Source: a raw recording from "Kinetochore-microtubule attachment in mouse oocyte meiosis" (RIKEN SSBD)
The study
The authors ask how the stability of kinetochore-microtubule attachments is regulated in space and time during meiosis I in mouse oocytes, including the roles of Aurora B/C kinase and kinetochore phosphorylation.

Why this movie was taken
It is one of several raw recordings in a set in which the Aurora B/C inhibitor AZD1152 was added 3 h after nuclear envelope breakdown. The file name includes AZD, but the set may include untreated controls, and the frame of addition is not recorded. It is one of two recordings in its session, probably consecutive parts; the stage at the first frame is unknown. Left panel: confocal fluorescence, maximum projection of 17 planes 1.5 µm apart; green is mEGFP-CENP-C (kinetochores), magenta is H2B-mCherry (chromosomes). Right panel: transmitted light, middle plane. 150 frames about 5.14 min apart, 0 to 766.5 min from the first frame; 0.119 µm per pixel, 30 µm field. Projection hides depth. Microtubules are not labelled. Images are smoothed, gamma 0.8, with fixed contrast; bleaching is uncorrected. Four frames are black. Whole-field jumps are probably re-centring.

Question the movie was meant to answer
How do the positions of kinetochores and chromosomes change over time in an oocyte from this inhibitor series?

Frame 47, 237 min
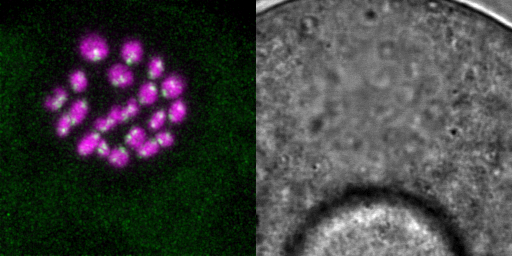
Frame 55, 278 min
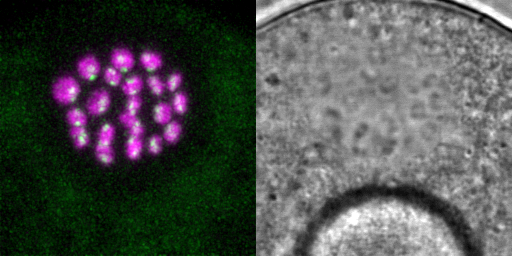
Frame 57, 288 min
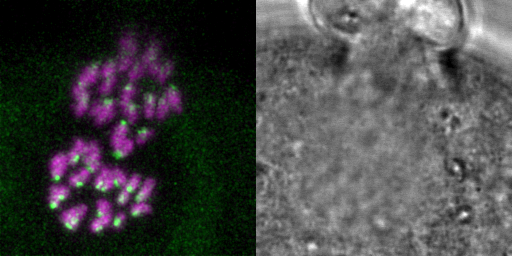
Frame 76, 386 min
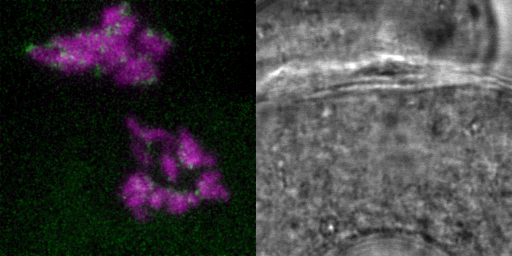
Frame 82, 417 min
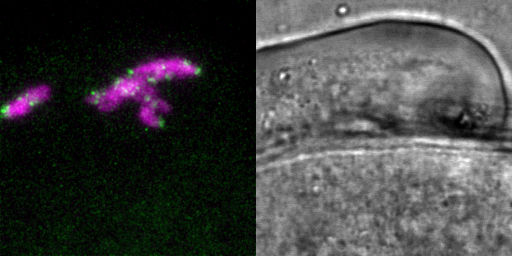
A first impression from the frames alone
CENP-C transiently coats all chromatin between the meiotic divisions, then drops as the mass opens. Seen: foci remain at 304-324 min, but CENP-C also fills the whole H2B mass. Earlier measurement put its typical level there about three times the 283 min value, while H2B rose by only about a quarter. At 350 min the coat is thinner, and at 370 min CENP-C is again mostly in foci on separated bodies. Packing alone should raise both markers alike. Inference: low CDK1 activity, or loss of another phosphorylation, may let spare CENP-C bind chromatin until CDK1 returns. The study design does not predict this, and it could serve as a live reporter of interkinesis. Overexpressed tagged protein may exaggerate it.

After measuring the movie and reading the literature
Kinetochore protein briefly coats chromosomes between meiotic divisions
In three of three mouse oocytes filmed through the first division, a tagged protein that normally marks only kinetochores also spread over the chromosomes around or after division and then left; in two of the three it stayed about an hour and left abruptly, before the chromosomes moved apart.

What cannot be tested here comes first. There is no kinase readout, free-GFP control, unprojected stack, endogenous tag or identified untreated oocyte, so the cause of this effect is inferred.

CENP-C is a kinetochore scaffold, and through metaphase I the tagged protein sits in discrete spots. Around division it also spreads along the chromosomes in 3 of 3 oocytes filmed through anaphase I. In L4 the green/H2B ratio between spots rises from 0.08-0.25 to 0.69 within about 20 min of anaphase and returns to 0.20 by frame 72. Far from spots the change is larger, 0.04-0.13 to 0.63. The first reader's observation is confirmed. L2 is stronger (0.2 to 1.0-1.1); L17 is weaker (0.28 to 0.69).

Could projection have produced it? In L4 and L2, very unlikely. Digitally repacking uncoated chromosomes reaches only 0.13-0.31, and compact polar-body chromatin stays near 0.2. In L2 one chromosome set carries 2.7 times the green of the whole set before division, with less H2B. The coat also goes while the mass is still packed: frames 68-69 in L4 and 49-50 in L2, each 12 frames (about 62 min) after anaphase. The title therefore needs correcting: loss precedes opening, in 2 of 3.

L17 speaks against a uniform event. Its rise starts before division, its end is gradual, and repacking gives 0.31-0.45 against a plateau of 0.49-0.55, so packing may contribute there.

L14, which ends before anaphase, shows a weaker coat soon after nuclear envelope breakdown. It fades over about 125 min on bodies that are spread apart. This is one oocyte.

The best account is reversible binding of surplus CENP-C to ordinary chromatin, probably governed by M-phase kinase activity. CDK1 fits: its cyclin B1-associated activity is undetectable at meiosis I exit (PMC12436617), and Repo-Man is a mitotic precedent. Aurora, PLK1, phosphatases or access to a cytoplasmic pool could give similar timing. Depletion of the cytoplasm was seen in L4 but not L2. Overexpression may set the amount.

The source abstract does not mention this; the paper could not be read. Ten searches found no report of it. The nearest paper opened, PMC13679647, films exogenous CENP-C in mouse oocytes and reports kinetochore localisation in the passages read; its Videos 7 and 8, including mNeonGreen alone, are the obvious place to look next. What remains as new is the transient coat and its timing: a new case of a known kind, in three oocytes from one experimental date.

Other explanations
1. Packing/projection (5% as main cause in L4 and L2; 15% in L17, where it may contribute). Against: uncoated frames repacked by max or sum reach 0.13 (L4 frame 40), 0.24 (L4 55), 0.31 (L2 34) versus observed 0.66-1.0; loss at constant area in 2/3; packed polar-body chromatin 0.18-0.20 (L4 frames 82-100). For, in L17: the peak coincides with the smallest area (42 µm²); repacking gives 0.31-0.36 from frames 30 and 36, and 0.45 from frame 61, not far below its 0.49-0.55 plateau.
2. Free GFP or protein trapped in a nucleus-like space (10%). No free-GFP control. Against: green falls with the H2B edge and is at 4-9% of the inside value by 6-9 px out, like H2B; no nucleus is seen. Slightly for: green at the edge is somewhat higher than H2B in L4 and L2 (0.44-0.72 versus 0.40-0.51), though peripheral kinetochores would also do this; not in L17.
3. Bleed-through, gain or depth (2%): late H2B is as bright with ratio 0.08.
4. Overexpression sets the size (65%; compatible with the explanation, untested).
5. Aurora B/C inhibitor effect (15%): cannot be excluded, because no untreated cell is identified.
6. New synthesis rather than recruitment (10%): a one-frame fall of 1.5-1.7x (274 to 165; 407 to 266) argues for release. But cytoplasmic signal fell across anaphase in L4 only, not L2, so depletion of the pool is not shown.

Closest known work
Nearest: PMC13679647 (passages opened). Mouse oocytes expressing mNeonGreen-CENP-C from injected mRNA, filmed from GVBD to metaphase II. Same: tagged exogenous CENP-C, same cell and stages. Differs: passages read report kinetochore localisation only. Its Videos 7 and 8 (mNeonGreen alone, mNeonGreen-CENP-C) cover this window and may already show the coat; not viewable here. Left as new: the transient coat, its timing and its loss before spreading.
PMC3480639 (passages opened): Repo-Man loads onto bulk chromatin at anaphase onset, controlled by CDK1-cyclin B. Differs: another protein, mitosis.
PMC12436617 (passages opened): undetectable cyclin B1-Cdk1 activity at meiosis I exit in mouse oocytes. Differs: no CENP-C in passages read.
PMC10721191 (passages opened): Drosophila oocytes, ectopic CID recruits CENP-C to chromatin. Differs: needs ectopic CENP-A, not transient.
PMC4236741 (passages opened): CENP-C mislocalised in CENP-A-overexpressing cells. Differs likewise.
A 2019 JCB paper on CDK1 phosphorylation of CENP-C is recalled only; the id tried was not in the collection, and search 22 did not return it.

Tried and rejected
Packing: repacking simulation in L4, L2 and L17, constant-area loss, packed polar-body control; rejected as main cause in L4 and L2, partly open in L17. Focus spill: distance profiles, rejected. Clipping and bleed-through: bounded. Trapping in a nuclear space: edge profiles, not supported. Cytoplasmic depletion: inconclusive. Polar-body coating: L17's two masses are both coated at frames 44-47; in L4 the polar-body set is out of view or focus until frame 73, when it is uncoated. GV-stage ratios in L14 are unreliable because H2B is dim. Claim of one common abrupt release: narrowed to 2 of 3.

